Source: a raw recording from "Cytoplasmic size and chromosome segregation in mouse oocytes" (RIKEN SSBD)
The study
The authors artificially decrease or increase the cytoplasm of mouse oocytes, film controls alongside, and ask whether cytoplasmic size affects the acentrosomal spindle and chromosome segregation in meiosis I.

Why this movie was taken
It is one recording of many, made to compare oocytes of different cytoplasmic size. Whether this oocyte is halved, doubled or control was not recorded, nor was the stage at the first frame. Left: confocal fluorescence, a maximum projection of 11 planes 4 µm apart, so depth is lost and objects at different heights overlap. The archive names no markers; green (EGFP channel) is probably spindle microtubules and magenta (mCherry channel) probably chromosomes, both inferred. Right: transmitted light, middle plane only. The field is 53 µm (0.119 µm per pixel). There are 162 frames about 5.17 min apart, 0 to 832 min; 36 are missing and appear black. Images are smoothed, gamma 0.8, with one fixed contrast per channel, so a weak channel may show mostly background; bleaching is uncorrected. Jumps of the whole field are probably the microscope re-centring. It was not chosen for its content and may be uneventful.

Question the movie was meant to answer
How do the spindle and chromosomes behave over time in this oocyte, for comparison with oocytes of other cytoplasmic sizes?

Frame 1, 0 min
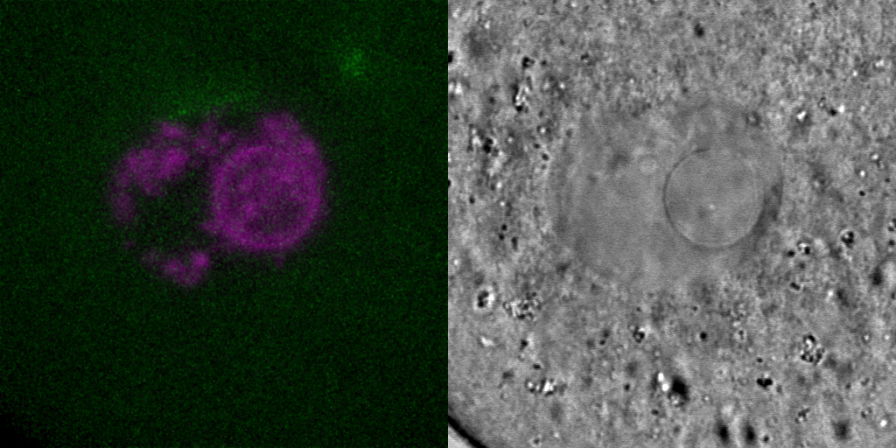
This is a mouse oocyte still in prophase I arrest or just leaving it, with its large nucleus (the germinal vesicle) present. A smooth, organelle-free region about 27 µm across sits in granular cytoplasm, holding a round nucleolus of about 12 µm. The nuclear border is clear beside the nucleolus but soft elsewhere, so I cannot tell whether the envelope is fully intact. The probable chromosome marker rims the nucleolus and forms clumps toward the nuclear edge. This resembles the "surrounded nucleolus" arrangement, which in other work marks fully grown, transcriptionally quiet oocytes able to resume meiosis.

The probable microtubule marker is faint: a hazy patch lies against the nucleus and a small focus lies farther out in the cytoplasm. These may be acentriolar microtubule-organising centres. No spindle is present.

Normally, Cdk1 activation dissolves the envelope, chromosomes condense, and microtubules from many such centres, with no centrosomes, sort into a bipolar spindle. It aligns the paired homologues, moves to the cortex, and segregates one set into a polar body. Cytoplasm supplies the spindle's building material and dilutes nuclear factors, so its volume could alter spindle size, alignment and checkpoint strength. Only part of the cell edge is in view, so this oocyte's size remains unknown.

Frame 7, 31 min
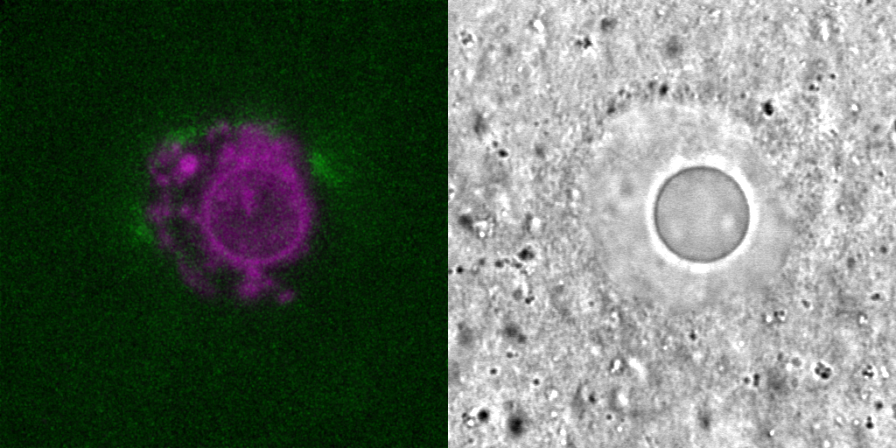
The oocyte still holds its germinal vesicle, but the nucleus appears to be preparing for breakdown. Its organelle-free region stays about 24–26 µm across and changes from oval to rounder, while the nucleolus, still about 11–12 µm wide and intact, shifts from one side toward the middle. Nuclear rotation could contribute to both changes. The border was smooth and distinct at 10–16 min, so the softness noted at 0 min was probably focus and the envelope was likely intact then. By 31 min it looks more irregular, which may be early weakening, but breakdown is not established.

The probable chromatin draws in from about 26 to 20 µm across, with bright clumps and strands around the nucleolus, consistent with early condensation or with rotation in projection. The probable microtubule marker now forms several small foci against the nucleus, and the distant focus is no longer seen. It may have joined them; in other work, microtubule-organising centres gather at the envelope before breakdown. No spindle has formed.

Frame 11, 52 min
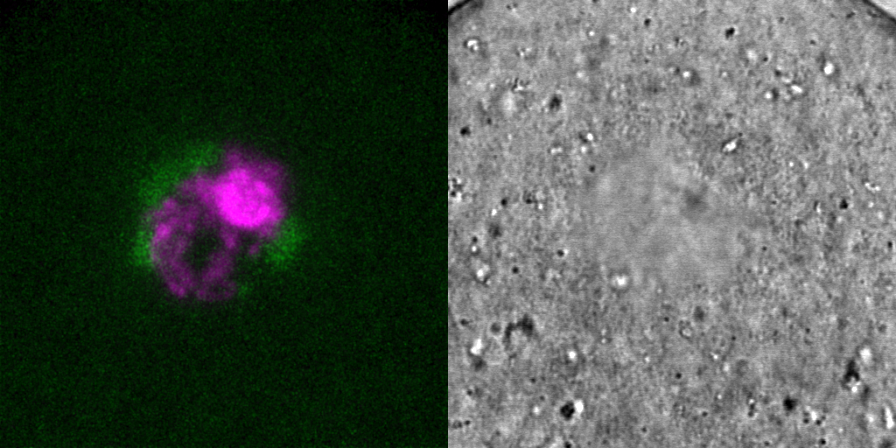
The oocyte has broken down its germinal vesicle and resumed meiosis I. At 36 min the nuclear border is round and crisp, so the irregularity I noted at 31 min was probably focus. By 41 min the border is angular and creased, consistent with an envelope losing its support while the nucleolus persists. By 52 min the border and nucleolus are gone, and only a soft clear patch of about 19 µm remains as granular cytoplasm closes in. Cdk1 probably drives this by phosphorylating lamins, pore proteins and nucleolar components.

Released from the nucleolar surface, the probable chromatin has compacted: its 12 µm rim is replaced by a bright 8 µm mass with looser strands looping beside it. The brightness probably reflects crowding, though overlap in projection adds to it.

The probable microtubule marker has spread from foci into arcs by 41 min, then follows the chromatin inward. This suggests nucleation around the chromosomes, without a bipolar spindle yet.

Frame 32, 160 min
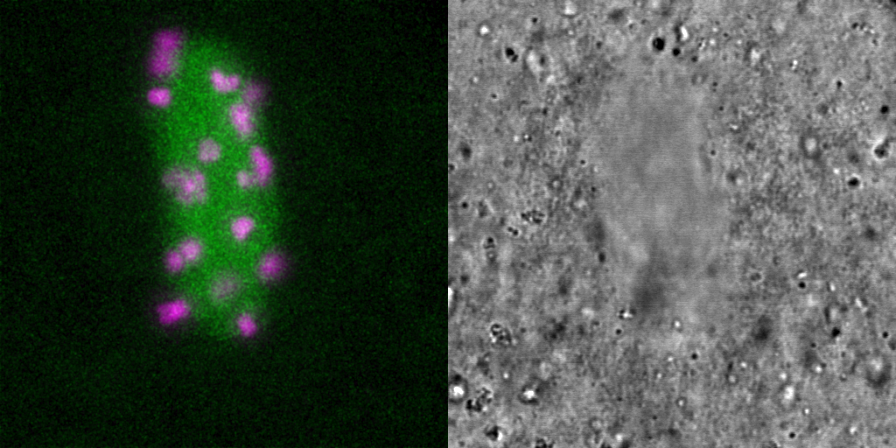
The oocyte has assembled and stretched a spindle, but its chromosomes have not aligned. By 72 min the probable chromatin has resolved into separate compact bodies, presumably paired homologues, which confirms condensation. By 88 min they loosen around a brightening microtubule mass, and by 124 min this has become an elongated spindle about 33 µm long. Growth then slows: at 160 min it is roughly 36 by 13 µm, barrel-like with broad ends. The organelle-free patch elongates with it, as expected if microtubules exclude granules.

Probably chromosome-driven nucleation supplied the microtubules, and kinesin-5 slid them apart while acentriolar organising centres sorted to both ends.

Many chromosomes lie along the spindle's sides, some near its ends, suggesting they were carried outward on its surface. In other work, such early prometaphase scattering precedes congression, so it is not yet an error. The spindle is long, but bipolar sorting and attachments cannot be judged here, nor does length alone reveal cytoplasmic size.

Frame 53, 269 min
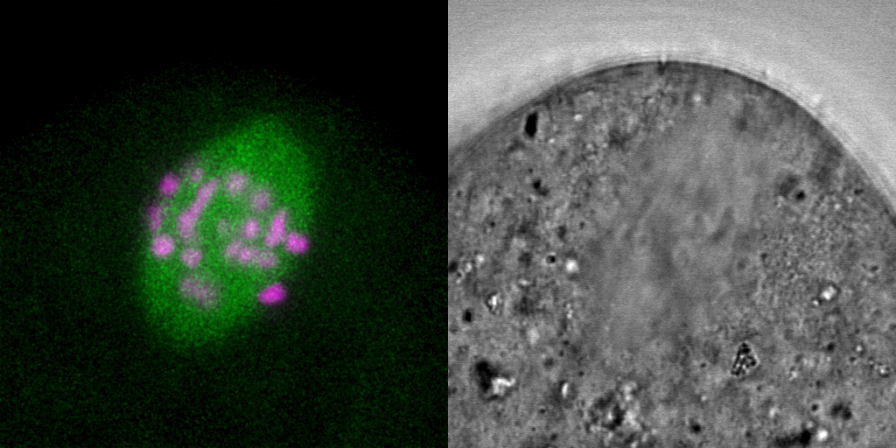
The oocyte is gathering its chromosomes toward the spindle's middle while the spindle becomes shorter and stouter. The scattering seen at 160 min was therefore largely temporary. The probable chromatin spans nearly the whole spindle until about 196 min, then draws in quickly, reaching a band roughly 15 µm deep by 248 min and tightening little afterward. Many bodies still lie off the equator, so this is partial congression, not metaphase.

Kinesins on chromosome arms and kinetochores probably push and carry the homologue pairs inward. Several become elongated along the spindle axis by 248 min, as if pulled toward both poles, though stable attachment is unproven.

The spindle shrinks from about 36 to 30 µm and widens to about 19 µm, perhaps as inward forces better balance kinesin-5 sliding; tilt could contribute. It turns obliquely, and its centre comes modestly closer to the visible cortex, possibly early actin-driven migration, although re-centring brought that edge into view. The short arc cannot establish oocyte size.

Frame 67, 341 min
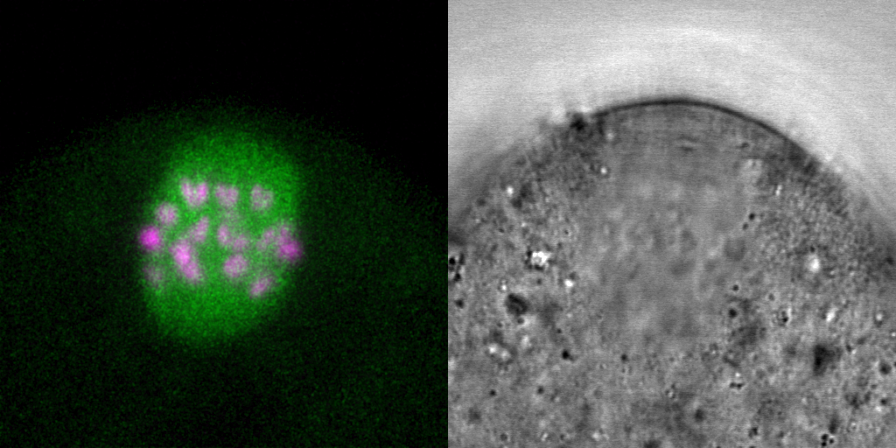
The oocyte brings its chromosomes into a compact, nearly equatorial band, then the spindle probably tips toward the viewer. Between 279 and 305 min most of the probable chromatin tightens to about 7 µm deep, approaching metaphase alignment. One body lags on the spindle surface toward the pole farther from the visible cortex until 305 min, then is no longer separate by 315 min, consistent with late congression.

By 341 min the bodies spread again to about 14 µm, in a broad oval, while the spindle outline shortens to about 25 µm. A tilted plate would produce both changes in projection, but real loss of alignment cannot be excluded. Several bodies look two-lobed, as paired homologues would, and no two sets separate.

The spindle centre lies roughly 16 µm from the visible cortex, against 20 µm at 269 min, and the organelle-poor zone now reaches the cortex. This strengthens the case for migration, probably actin-driven, although tilt could change the apparent distance.

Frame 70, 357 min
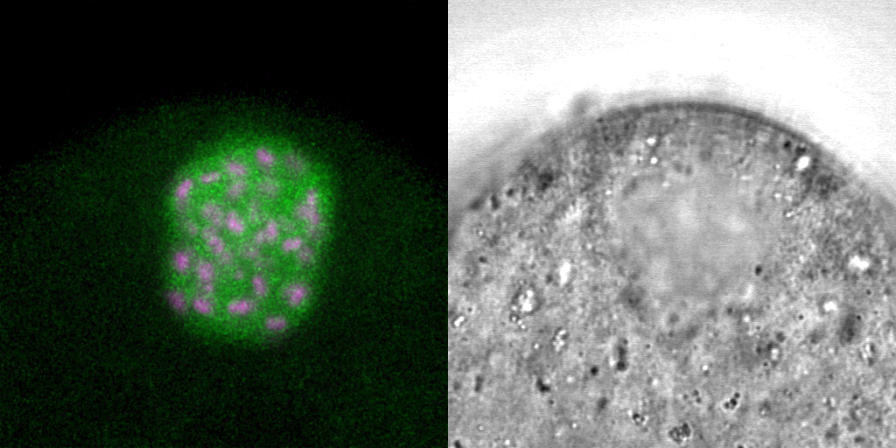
The oocyte most likely enters anaphase I between 351 and 357 min, roughly 5 h after germinal vesicle breakdown. At 351 min the spindle still carries bulky, often two-lobed bodies, about as many as the 20 pairs expected. One frame later it holds clearly more, around 30 or so, each smaller, and the probable chromatin spreads from about 14 to 20 µm, nearly to both ends of the spindle outline. Rotation alone could widen the spread but should not shrink and multiply the bodies, so homologues have probably parted. The persistence of paired bodies until 351 min favours tilt over lost alignment at 341 min.

Underneath, APC/C has probably destroyed securin and cyclin B1, freeing separase to cut arm cohesin while protected centromeric cohesin keeps sister chromatids together.

The two sets overlap in this tilted projection, so lagging or missegregation cannot be judged. The spindle centre remains about 16 µm from the visible cortex, and no polar body has formed.

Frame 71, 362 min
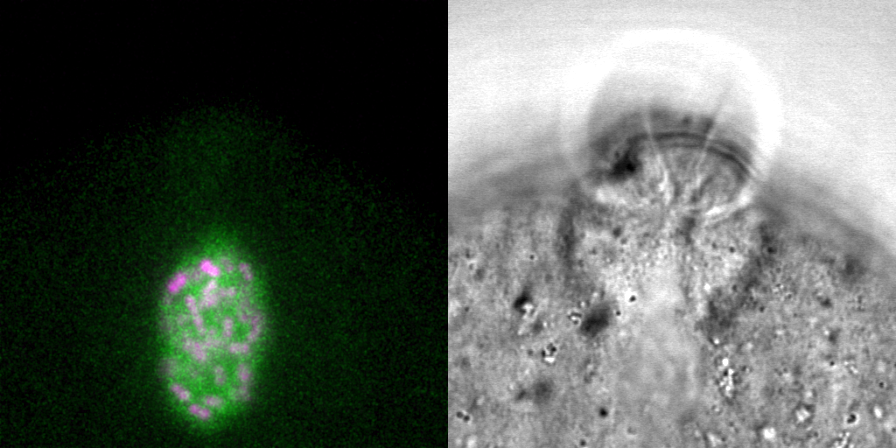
The oocyte's cortex has become strongly contractile, as expected after anaphase onset. Within one frame it pushes out a rounded, clear bulge about 20–25 µm wide over the spindle, with fine folds converging at its base, as if a ring were pulling in. Falling Cdk1 activity probably releases RhoA, actin and myosin II to do this, making it probably an early polar body. Cytoplasm squeezing through a gap in the zona could look similar.

The spindle is not seen to enter the bulge. It lies beneath the base, narrows from about 20 to 14 µm and lines up with the bulge, with its near end tapered and a granule-poor track leading outward. Its centre goes from about 16 to 24 µm from the projected cortex in these five minutes. In other work the anaphase I spindle is driven into the cortex instead, making it protrude (PMC6168559), so a real retreat by contraction or streaming would be unusual. The division axis may equally be starting to turn out of the plane, which would add to the apparent distance.

The probable chromosomes are now slender rods, some drawn out along the spindle, which supports separated homologues. They still span about 19 µm without two distinct sets; tilt, incomplete separation or lagging could explain that. No chromosomes are seen in the bulge, so successful segregation is not established.

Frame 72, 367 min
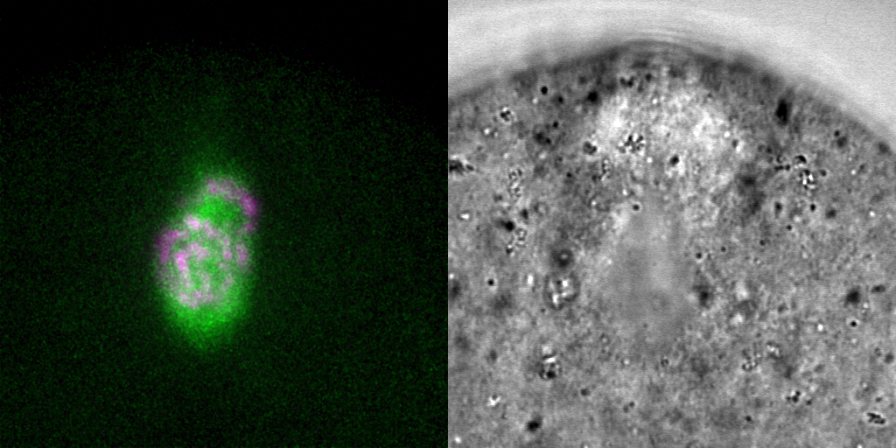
The oocyte no longer shows its bulge in profile, but this does not settle whether the bulge was withdrawn. The cortex over the spindle is again a smooth arc, and a pale, granular dome about as wide as the bulge lies beneath it. That cytoplasm may have flowed back, as after a transient actomyosin contraction, or the bulge may have turned above or below the middle plane, so that it overlies the cell and no longer breaks its projected outline. An early polar body therefore remains possible, with no abscission in view.

The probable chromosomes regroup from scattered rods into a curved cap at the cortex-side end and a larger, rounded cluster deeper in the spindle, with probable microtubules between them. Their span falls from about 19 to 15 µm. These are probably the two homologue sets in oblique view, but their apparent sizes are unequal, and overlap prevents judging equal segregation. The spindle, about 21 µm long, has its centre roughly 25 µm from the projected cortex. It may lie deep, or lie closer to cortex that faces along the line of sight.

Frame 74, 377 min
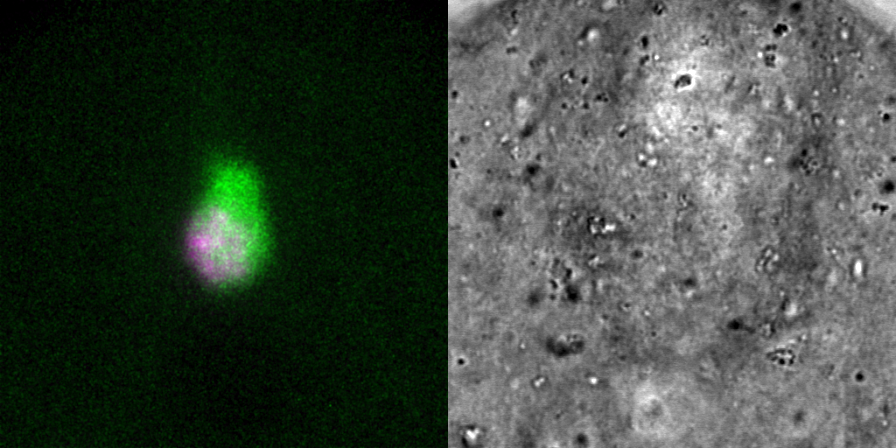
The oocyte's spindle appears to shrink and move away from the visible cortex, although much of this may be the division axis turning toward the line of sight. By 372 min the cortex-side cap of probable chromosomes is gone, and the rest sit in one cluster at the deep end. A tapered body of probable microtubules, with no resolved chromosomes, points toward the cortex. The cap may have rejoined the cluster, lie over it in projection, or have left the imaged depth, so my suggestion of two homologue sets at 367 min is unconfirmed.

By 377 min the spindle is about 15–17 µm long and the cluster 8–9 µm wide, its rods blurred. Clumping after anaphase could do this, but the granule-free zone has also left the middle plane, so movement out of focus is likely to contribute. The remaining microtubule signal brightens as its area falls, as when microtubules between separating chromosomes bundle into a midzone, so simple disassembly is unlikely.

The spindle lies roughly 27–29 µm from the projected cortex at 372 min. The pale cytoplasm moves inward from the cortex together with it, while the cell outline broadens. Streaming could carry both inward, but turning of the whole division site would look the same. No polar body is in view.

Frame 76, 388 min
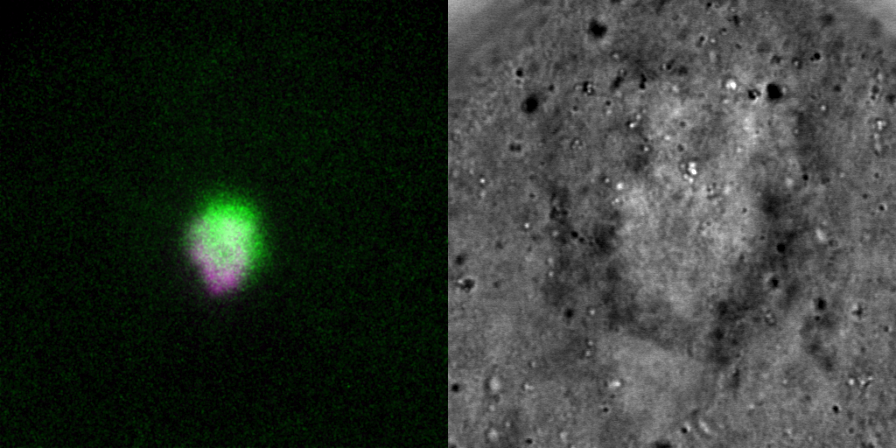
The oocyte's spindle keeps losing apparent length while its microtubules become denser. The probable microtubules withdraw their tapered cortex-side end by 382 min and form a rounded mass by 388 min, so the whole figure shrinks from about 17 to 12–13 µm while staying about 9 µm wide. Its signal grows brighter as its outline shrinks, which fits a bundling anaphase midzone tipping until it is seen nearly end-on better than a spindle depolymerising from one end, although some loss cannot be excluded.

The probable chromosomes stay as one blurred cluster, now reaching slightly beyond the microtubules at the deep end. No second set is detectable; an end-on partner could lie beyond the imaged depth, so segregation remains unproven.

A granule-poor zone about 15 µm wide, flanked by darker granular cytoplasm, now surrounds the spindle's position and extends back toward the cortex. It is larger than the spindle itself. It may be cytoplasm streaming inward, or an out-of-focus part of the division site lying above or below the middle plane. The cortex is leaving the field; the remaining arc puts it roughly 30 µm away in projection, and no polar body is seen.

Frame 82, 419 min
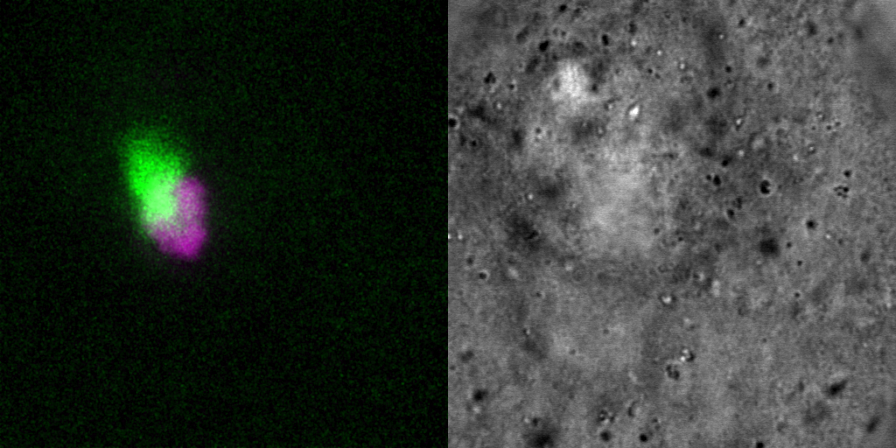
The oocyte still holds a compact spindle, with its bright chromosomes at the deep end and the first trace of a partner set beyond the other. The probable microtubules, rounded at 388–393 min, show a tapered end toward the cortex again from 403 min, and the whole figure lengthens from 12–13 to about 18 µm. Smooth re-extension as chromatin and microtubules separate sideways suggests that the earlier shortening was largely tipping toward end-on rather than depolymerisation, though some regrowth is possible.

Side-on, the bright chromosomes form one dense crescent, about 10 µm long, cupping the deep end. Individual bodies no longer resolve, as when anaphase chromosomes clump. Beyond the tapered microtubules, about 16–19 µm from the crescent, a very faint arc of chromatin-marker signal appears at 403 min and is clearest at 414–419 min. It is blurred and lies where the microtubule marker is at background, so it is probably the second homologue set near the edge of the imaged depth. This favours a late-anaphase figure over two sets collapsed together, but the arc is too weak to show how much chromatin it holds.

The granule-poor zone fades to a diffuse patch near the spindle. A small pale spot, about 5 µm wide, persists beyond the tapered end; its identity is unclear. No polar body is in view.

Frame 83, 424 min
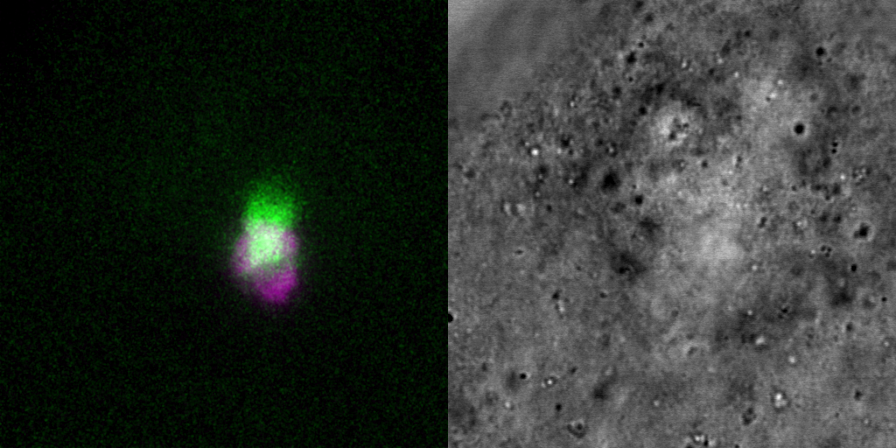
The oocyte's compact spindle has mainly turned in place, revealing how the chromosomes sit on it. The crescent of probable chromatin seen at 419 min along one side and the deep end now flanks the microtubules on both sides as well as capping that end. This suggests a cup about 8 µm wide, open toward the cortex, into which the microtubules insert. In other work, late-anaphase chromosomes can bunch around a pole in a similar way. The whole figure shortens from about 18 to 15 µm, which tilting could explain without microtubule loss.

The spindle keeps its position relative to the pale spot, so it has not migrated; the field was re-centred. The cortex returns to view about 30 µm away in projection, with no bulge on the short stretch seen, so the contraction at 362 min has not visibly resumed there. The pale spot now contains dark granules, perhaps an organelle cluster, and carries no chromatin signal.

The faint arc of chromatin signal beyond the tapered end is no longer detectable. Since the figure shortens in the same frame, the probable partner set has more likely tipped out of the imaged depth again than rejoined the cup, but this is not proven.

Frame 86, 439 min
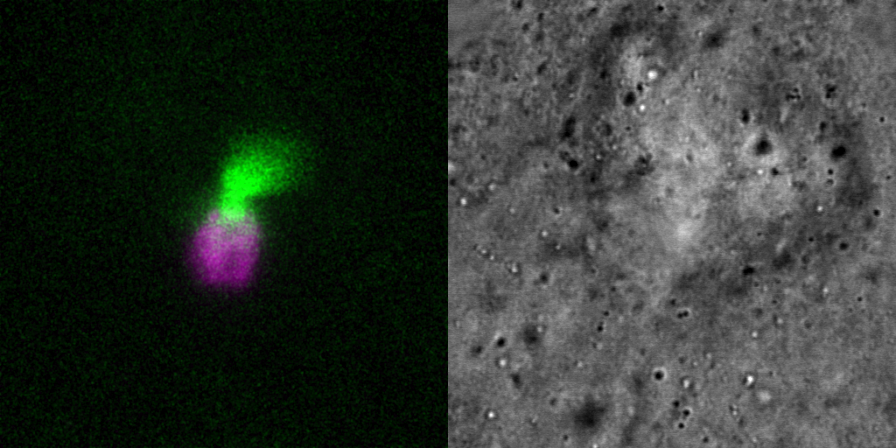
The oocyte's microtubules and retained chromosomes are drawing apart, and the microtubules take on the pinched form of a late-anaphase midzone. By 434 min the probable microtubules that overlapped the chromatin at 424 min meet mainly its cortex-facing side, through a neck that narrows to about 3 µm, then bend sideways and flare into a broad, fainter fan. The figure reaches about 19–20 µm from 15 µm. Tilting back to side-on could restore the length and remove overlap, so the deep cup I described at 424 min was probably partly projection. The neck and bend look like real reshaping: a closing cytokinetic ring probably squeezes the bundled microtubules, while turning of the two sides against each other could bend them. The ring itself is not seen.

The probable chromatin rounds from an irregular mass to a smooth one, about 9 µm across. Merging after anaphase or early decondensation could explain this, but no nuclear border is visible.

A trace of chromatin signal, barely above background, lies beyond the fan about 18–19 µm from the retained mass at 434 min and is not distinct at 439 min. It is consistent with a partner set near the edge of the imaged depth, but too weak alone to exclude failed segregation. No polar body is in view.

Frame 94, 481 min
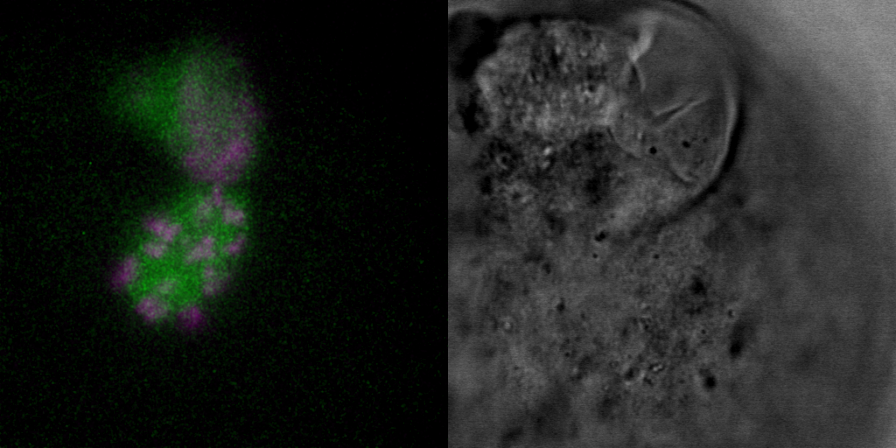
The oocyte has probably segregated its homologues and is moving into meiosis II. The merged chromatin turns uneven at 444 min, resolves into separate bodies by 455 min, and opens around weak microtubules at 460 min. By 481 min at least a dozen compact bodies are scattered over a new, rounded microtubule mass about 17 by 13 µm. Rising Cdk1 activity probably drives this re-individualisation and chromatin-based nucleation without an intervening nucleus, giving prometaphase II.

The partner set comes into view at the same time. A faint, blurred band of chromatin signal lies along the far edge of the flaring fan at 450–455 min and brightens by 460 min, about 16–18 µm from the retained chromosomes. The fan thus lies between two chromatin masses and narrows at a neck beside the retained one, as expected of an anaphase midzone pinched by cytokinesis. By 481 min, after a gap in recording, the second mass is large and diffuse and overlaps the fan's remnant and a rounded, folded dome, probably the first polar body.

The dome is sharp in the middle plane while the oocyte's own edge is blurred, so the division site probably lies on cortex facing along the line of sight. The long distance to the visible edge at 372–424 min need not mean that the spindle lay deep. Unequal depth prevents counting chromosomes or judging segregation accuracy.

